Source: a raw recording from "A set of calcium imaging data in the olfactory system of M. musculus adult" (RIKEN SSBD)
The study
In vivo two-photon GCaMP imaging of the adult mouse olfactory system (sensory neuron cell bodies, their axon terminals in glomeruli, mitral/tufted cells), made to compare activity during nasal airflow and during odors at several dilutions.

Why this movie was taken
It is one trial of a series that also has odor trials (e.g. benzaldehyde 1:2000); here the stimulus is an increase in nasal airflow, rates unknown. The site is olfactory bulb glomeruli; that the signal is from mitral/tufted cell dendrites is inferred. GCaMP variant not recorded. Artificial sniffing, one cycle per 0.6 s (inferred). Stimulus times are not recorded; onset near 43 s is inferred from signal timing in sampled trials of the series, offset unknown. Both panels show the same 457 x 24 µm strip (0.66 µm per pixel, enlarged 3x). Top: fluorescence in gray, fixed contrast. Bottom: dF/F against the mean of 36-41 s, blurred: black no change; red, yellow, white increasing (+30, +80, +150%); blue -25%, cyan -50%. Detector offset not subtracted. 260 frames, 0.108 s apart, each the mean of 3 scans, covering 36.0-63.9 s of a 70 s recording. No motion or bleaching correction, so tissue shifts can appear as dF/F changes.

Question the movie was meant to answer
Does fluorescence in this strip change when nasal airflow is increased, and if so when, where and in which direction?

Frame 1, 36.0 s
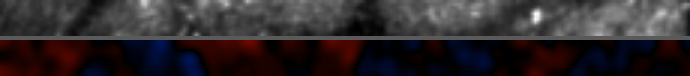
Olfactory bulb glomeruli are where sensory neurons expressing the same odorant receptor converge and release glutamate onto the apical dendrite tufts of mitral and tufted cells. The GCaMP here probably sits in those tufts, so its fluorescence follows calcium entering during synaptic drive and spiking. Periglomerular and short-axon cells add inhibition within and between glomeruli, so a stimulus can raise calcium in some and lower it in others. In other work, many olfactory sensory neurons also respond to air pressure itself, through the cAMP pathway used for odors. Stronger airflow could therefore drive glomeruli without added odor, although it would also change the delivery of any background odorants.

The bulb is now in its pre-stimulus state, under inferred artificial sniffing. Textured neuropil, probably slices through several glomeruli, is broken by dark gaps that may be vessels or glomerular borders; one compact bright spot, several micrometres across, could be a small cell body or a thick dendrite. Calcium departs only weakly from baseline, in a patchwork of slight increases and decreases. This could be spontaneous or sniff-linked activity, but noise or small tissue shifts would look the same, and one frame cannot separate them. No glomerulus stands out as strongly active.

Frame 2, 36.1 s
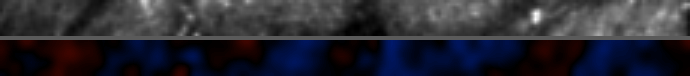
The glomeruli remain in their pre-stimulus state, but a weak dip passes through several of them together. Over about 0.1 s, the neuropil on both sides of the central dark gap and beyond the compact bright spot falls by roughly 4 to 6% of baseline and ends slightly below it, while the weak neuropil just outside the small bright puncta hardly changes. The neuropil's texture and the bright spot look much the same.

A fall shared across stretches this large exceeds what independent photon noise should produce, about 1% for a whole stretch, and the tissue is displaced by less than 0.2 µm. A brief drop in sensory-axon input, letting mitral/tufted tufts clear calcium, is therefore more likely than noise. Fast GCaMP variants lose half their signal in roughly 0.14 to 0.28 s in fly visual neurons [PMC10060165], so a dip of a few percent within one frame is possible. A sniff-linked source would still have to recur with the inferred 0.6 s cycle. Inhibition need not be invoked yet.

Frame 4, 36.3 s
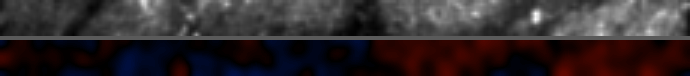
The glomerular neuropil on the bright-spot side of the central dark gap brightens from slightly below baseline to about 6% above it. The stretch beyond the compact bright spot starts first, about one frame ahead, and the stretch between the spot and the gap follows with nearly all its rise in the last 0.1 s. The dark zone around the spot stays near baseline; across the gap, most of the tissue remains just under baseline.

A weak rise that follows neuropil boundaries fits a small shared input, probably sniff-driven glutamate release from sensory axons raising calcium in mitral/tufted tufts. GCaMP can brighten this quickly, and the regional difference could reflect glomeruli with different receptor sensitivity or sniff timing. Such coherence makes photon noise alone a poor explanation, and a slight focal shift should also have changed the small, sharp bright spot, which moves by only a percent or two. A sniff-linked rise should return near 36.9 s. It falls well before the inferred airflow step, so it belongs to baseline.

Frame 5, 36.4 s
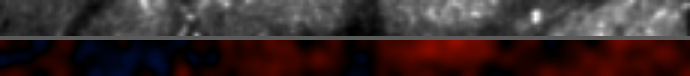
The mitral/tufted tufts (as inferred) are probably still gaining calcium in all three responsive stretches. Neuropil between the central dark gap and the compact bright spot climbs furthest, to about +10%, while the stretch beyond the spot, which started first, slows and reaches about +8%. Across the gap, the adjacent neuropil moves from slightly below baseline to about +5%, roughly one frame later, and the stretch farther out remains slightly low.

A rise that builds over successive frames suits a brief burst of sensory-axon input, with GCaMP integrating the calcium. Glomeruli receiving different receptor inputs could differ in gain or sniff latency, giving this staggered rise, but lags near 0.1 s seen once are weak evidence for true timing. The central gap and the neuropil beyond the puncta take no part, which argues against a uniform brightness change, and the tissue texture barely alters. Repetition with the sniff cycle is still the needed test.

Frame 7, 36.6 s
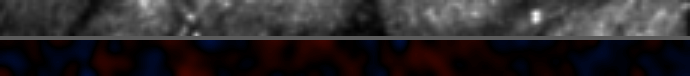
The weak calcium rise in the glomeruli is already subsiding, so it was a brief event. The neuropil beyond the compact bright spot fades first and ends slightly below baseline. The stretch between the gap and the spot peaks at 36.4 s, and the one across the gap peaks about one frame later; both stay raised through that later frame, then fall to a faint, broken residue, while the neuropil farthest across the gap is a patchwork around zero.

A rise and fall within about 0.4 s fits one inferred 0.6 s sniff: sensory-axon glutamate release would wane, and the mitral/tufted tufts would clear their calcium. In other work, GCaMP6f resolves sniff-locked cycles in many tufted cells and some mitral cells of anesthetized mice [PMC7378796], so such a decline is plausible for a calcium signal. Tissue movement is a weaker reading: the strip is displaced by less than 0.2 µm, and the sharp bright spot and the outer neuropil do not share the swing. Another peak near 37.0 s would support a rhythmic source.

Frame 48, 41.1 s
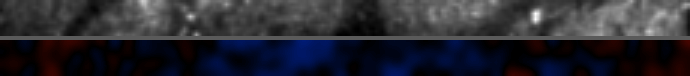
The glomeruli have kept a weak rhythm going through every sniff-length cycle since 36.4 s, at about 0.60 s per cycle. Neuropil on both sides of the central dark gap is now below baseline, but it rose to about or slightly above baseline near 40.6-40.7 s and sank again by 41.0 s, so this is a trough rather than a lasting fall in calcium. Peak to trough, the swing averages about 11% between the gap and the compact bright spot, 9% across the gap and 8% beyond the spot. The stretch beyond the spot leads by about 40 ms, and the stretch across the gap follows by about 65 ms. The neuropil outside the small bright puncta mostly escapes the swing.

This regular recurrence fits sniff-paced glutamate release from sensory axons, with glomeruli differing in sensitivity, latency or calcium clearance. Rhythmic movement is a poor explanation, because displacement at this period is below 0.1 µm and the sharp bright spot swings by only about 2%. With no sustained shift, the airflow step should be judged against this oscillation, not a flat baseline.

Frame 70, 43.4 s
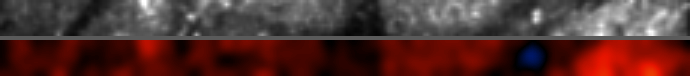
The glomeruli have probably begun responding to the stronger airflow. After several more weak sniff-length swings, the last peaking near 43.0-43.1 s on the bright-spot side and fading by 43.3 s, calcium signal jumps across almost the whole strip within one frame. The neuropil beyond the compact bright spot, which also led the resting rhythm, gains most, about +23% on average and nearly +40% at its strongest point; stretches flanking the central dark gap rise to about +8 to +13%, and even the neuropil outside the small puncta, silent until now, rises by about 10%.

Stronger flow probably recruits more sensory axons, through mechanical sensitivity or faster delivery of background odorants, and their glutamate drives the mitral/tufted tufts. The uneven gain suits glomeruli with different receptor inputs, and the rise slightly precedes the next expected sniff peak, near 43.6 s.

The bright spot itself dims by up to about 10% in this frame. The tissue shows no matching displacement, so noise in a small structure is as likely as a real change. Brightening that fills a whole stretch with its texture preserved favours calcium. Persistence over the next frames would confirm it.

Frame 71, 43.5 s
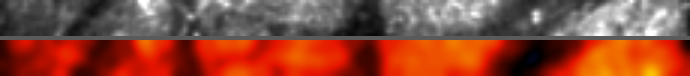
The glomeruli are now responding strongly and almost together, confirming the onset I called probable. Within about 0.1 s, the neuropil on both sides of the central dark gap climbs from a weak rise to roughly +35 to +50%, and the weaker neuropil outside the small puncta to about +20 to +30%. The stretch beyond the compact bright spot still leads, reaching about +70% in one small patch. This far exceeds the earlier swings.

Stronger flow probably makes many sensory axons release glutamate in near synchrony, depolarizing the mitral/tufted tufts and opening their calcium channels. Involvement of glomeruli along the strip suits a broad stimulus such as airflow, though background odorants could contribute. Timing near the expected sniff peak suggests the first stronger inhalation.

The central gap and the dark zone around the bright spot rise little, so the gain follows neuropil. With tissue texture preserved and no displacement, movement cannot easily explain it. The bright spot returns to about baseline, so its dip was brief rather than lasting inhibition.

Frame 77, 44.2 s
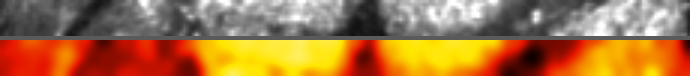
The glomeruli have split into two response styles. Neuropil across the central dark gap from the bright spot roughly doubles its gain by 43.8 s, reaching about +80 to +100%, and then holds it with only a shallow dip. The two stretches on the bright-spot side peak near 43.6-43.8 s, sag to roughly +40 to +45% by 44.0 s and climb again by 44.2 s. The stretch beyond the spot led at onset but has been overtaken.

That second rise comes about one inferred sniff after the first, so each stronger inhalation probably triggers a fresh volley of sensory-axon glutamate. In the phasic glomeruli, tuft calcium clears between volleys, perhaps helped by periglomerular inhibition. In the sustained one, longer or stronger input, or slower clearance, may bridge the gap; indicator saturation could also flatten it. The weak neuropil just outside the puncta, after reaching nearly +40%, also falls back by about half before 44.2 s, while the outermost stretch mostly holds its gain.

A drop of about 20 to 25 percentage points within about 0.2 s, with texture preserved, shows that this indicator can follow sniffs.

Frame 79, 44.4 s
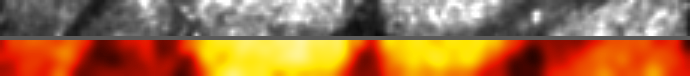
The second sniff response is already waning in some glomeruli while another is at its strongest. Neuropil beyond the compact bright spot, back at roughly +60% at 44.2 s, slips to about +45% by 44.4 s. The stretch between that spot and the central dark gap peaks near +80% at 44.3 s and has eased to about +70%. The slower glomerulus across the gap is still gaining, from about +84 to +93% on average, passing +100% in places, its highest level so far. The weaker outer neuropil changes little, with only a slight fall near the puncta.

The stretch beyond the spot also led at onset and faded first at 36.6 s, so its sensory axons may fire early and briefly in each sniff, or its mitral/tufted tufts may clear calcium faster. I grouped the two bright-spot-side stretches as one phasic type, but they now look like separate glomeruli with different timing. The further climb across the gap means that its indicator had not saturated. Periglomerular inhibition could help shorten the earlier responses, though its cells are not visible here. Texture is preserved and the decline is local, which argues against a tissue shift. A deeper trough near 44.6 s would support sniff pacing.

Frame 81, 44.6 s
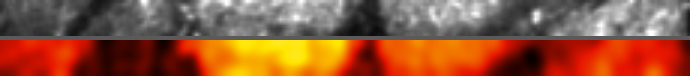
The three strongest glomerular stretches have all lost calcium after the second stronger sniff, including the one I called sustained. Neuropil beyond the compact bright spot fell first and has already bottomed at about +33% near 44.5 s. The stretch between the spot and the central dark gap follows, from about +80% at 44.3 s to +56% at 44.5 s and +47% now. Across the gap, the sustained glomerulus begins to fall about one frame later, to about +70% in its core and +60% toward its outer side. The weak neuropil just outside the puncta sinks below +10%, but the outermost stretch is still near +30%.

This decline arrives where the last trough, at 44.0 s, predicted, so it supports sniff-paced glutamate release; a rebound by about 44.8 s would complete the test. Between volleys, the mitral/tufted tufts probably extrude calcium at different rates, or their sensory axons stop firing at different times. "Sustained" therefore looks like slower decay rather than a separate response type. Unchanged texture and this staggered order argue against movement.

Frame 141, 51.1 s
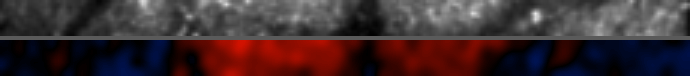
The glomeruli have lost most of their airflow response, yet the two flanking the central dark gap still follow every sniff. Averaged over each cycle, calcium signal fell steeply at first, with time constants of roughly 1.6 to 1.8 s in these two and faster elsewhere, then flattened to about +13 to +16%. Their rhythm stays about twice its resting size. Peaks near +30 to +35% across the gap around 48-49 s have shrunk to about +20%, so the stretch between the gap and the compact bright spot, still peaking near +27%, now exceeds its neighbour. The stretch beyond the spot, which led at onset, averages near baseline, with peaks of about +5 to +10%; neuropil outside the puncta averages near baseline too.

The stretch between the gap and the spot peaks near 50.8-50.9 s and the glomerulus across the gap about one frame later, the order seen at rest.

A fast decay to a plateau with enlarged sniff volleys fits adaptation under continuing flow better than a return to rest. Sensory axons have probably adapted; presynaptic inhibition could also cut their glutamate release. In other work, habituation to a 30 s odor reflected reduced peripheral input [PMC4585128]. The slight negative areas are too weak to establish inhibition.

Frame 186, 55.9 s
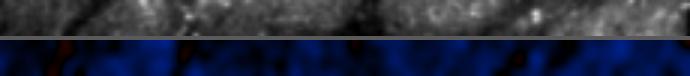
The glomeruli abruptly lose what remained of their airflow response. Until about 55.2 s, the two flanking the central dark gap kept answering each sniff, with peaks of about +19 to +27% between the gap and the bright spot and +15 to +21% across the gap. The next peaks, near 55.6-55.7 s, reach only about +7 and +5%, and by 55.9 s both dip slightly below baseline, as does most of the strip. The stretch between the gap and the bright spot still peaks first, so the latency order outlasts the strong response.

An extra signal and an enlarged rhythm that vanish together within about one sniff suit the end of the stronger flow better than slowly deepening adaptation. In the benzaldehyde trial of the same strip, these two glomeruli also drop from their plateau at about 55.3-56 s, roughly 12 s after onset. A common stimulus offset near 55.3 s is therefore likely, though unrecorded. Sensory-axon glutamate release has probably fallen, letting the mitral/tufted tufts clear their calcium.

The stretch beyond the bright spot and the neuropil just outside the puncta are each about 8% below baseline at this trough; one trough cannot show suppression.

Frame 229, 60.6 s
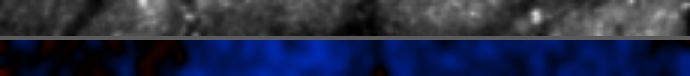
The glomeruli have moved past recovery into a sustained undershoot. The slower glomerulus across the central dark gap, which held the largest airflow response, passes 10% below its pre-stimulus baseline by 56.4 s and then stays roughly 9 to 17% low. The stretch between the gap and the compact bright spot averages about 11% low, and the stretch beyond the spot about 8%. Their sniff rhythm is reduced too: across the gap it falls to about 2 to 4% peak to trough, against 9% at rest, and in the neighbour to about 4 to 8%, against 11%.

Resting tufts probably carried some sniff-driven calcium, which adapted sensory axons or presynaptic inhibition could now withhold. In other work, suppressed calcium in mitral/tufted cells nearly always accompanies reduced glutamate input [PMC8059884], which favours weakened release over direct inhibition of the tufts; this movie reports neither.

The deficit ends sharply at the small puncta; neuropil outside them sits within a few percent of baseline. The same two gap-flanking glomeruli fall about 14% after the benzaldehyde trial, where the stretch beyond the spot stays near baseline, so bleaching or drift explains their deficit poorly. Here the bright spot also dims by about 9%, so some shared dimming may contribute, especially beyond the spot.

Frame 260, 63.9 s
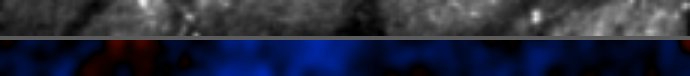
The glomeruli are slowly recovering from the undershoot, and their sniff rhythm grows back as they do. The stretch between the central dark gap and the compact bright spot has climbed from about 10% to 4% below baseline on average and rises just above baseline at 63.4-63.5 s before sinking again by 63.7-63.8 s. Its swing is near 9% peak to trough, close to its resting 11%. The slower glomerulus across the gap is deepest near 63.2-63.3 s and shallowest near 63.5-63.6 s, about one frame later than its neighbour; it still averages about 11% low, with a swing of about 6% against 9% at rest. Its deficit still ends at the puncta, beyond which the neuropil is slightly above baseline.

Mean level and rhythm recovering together suit sensory axons regaining their sniff-driven release. A lower resting calcium level, from lingering inhibition or slow membrane after-effects in the tufts, could add to the deficit, and local focal drift cannot be fully excluded.

Over the trial, stronger airflow probably drove a fast, broad, sniff-modulated rise that faded unevenly, with the lasting undershoot largest where the early gain was strongest and most prolonged.

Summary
In olfactory bulb glomeruli, sensory axons release glutamate onto mitral/tufted tufts, whose calcium this GCaMP probably reports. Before the airflow step, three stretches swung by about 8 to 11% every 0.60 s, without missing cycles; the stretch beyond the bright spot led, and the glomerulus across the central gap lagged. Calcium signal rose across nearly all neuropil at 43.4-43.5 s. The stretch beyond the bright spot gained most at first, but the slower glomerulus across the gap overtook it, reaching about +80% by 43.8 s and +93% at 44.3-44.4 s. Glomeruli partly fell and rebounded with each sniff.

The gain then decayed with time constants of roughly 0.6 to 1.8 s. In the two glomeruli flanking the gap it flattened to a modest plateau whose sniff swings stayed larger than at rest until about 55.2 s. Both gain and enlarged rhythm were lost within about one sniff, and signal stayed low to 63.9 s with a shrunken rhythm that slowly returned. Sensory adaptation and presynaptic inhibition probably shaped the decay, but neither was visible.

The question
Largely answered for when, where and in which direction. Fluorescence rises at 43.4 s, unmistakably by 43.5 s, close to the inferred airflow onset, and the response ends abruptly at about 55.3-55.9 s. The increase spans neuropil on both sides of the central gap, with little in the gap and around the bright spot. It is largest across the gap (43.8-45.0 s), becomes restricted mainly to the two flanking glomeruli by 51.1 s, and is followed by a regional decrease of about 8 to 14% (about 56-60 s), shallower by 63.9 s. Preserved texture and displacement below 0.2 µm at onset make movement a poor explanation for the rise. In the benzaldehyde trial of the same strip, both flanking glomeruli start and stop at nearly the same times, so a stimulus of about 12 s is likely. Without stimulus times, flow rates or repeats, one trial cannot establish that airflow caused the response or separate mechanical from odorant drive. The unsubtracted detector offset makes percentages approximate.

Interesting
1. The two flanking glomeruli switch from enlarged sniff responses to a deficit with a weakened rhythm at about 55.3-56 s, and do so in the benzaldehyde trial too. This probably marks stimulus offset, leaving adapted or presynaptically inhibited sensory axons; in other work, suppressed mitral/tufted calcium nearly always accompanies reduced glutamate input [PMC8059884]. The switch is clear, the cause uncertain. Log airflow, vary its duration, and image glutamate at the tufts with and without GABA-B receptor block.

2. The stretch beyond the bright spot shared the resting rhythm and led it, led at onset, and by 51.1 s had lost most of its gain while the flanking glomeruli kept theirs. Its sensory axons may respond early in each sniff and adapt quickly to stronger flow. I am moderately confident in the difference. Compare graded flow steps across trials while imaging sensory axon terminals.

3. Timing differed consistently: the glomerulus across the gap lagged its neighbour by about 65 ms at rest and during the response, and lagged in the benzaldehyde trial as well. The stretch beyond the spot led by about 40 to 55 ms here, but not during benzaldehyde. This could reflect receptor position, sensitivity, circuit timing or slower calcium clearance. Confidence in the lag is fairly high from many cycles, though it is below the frame interval; its cause is open. Use faster imaging aligned to recorded sniffs.

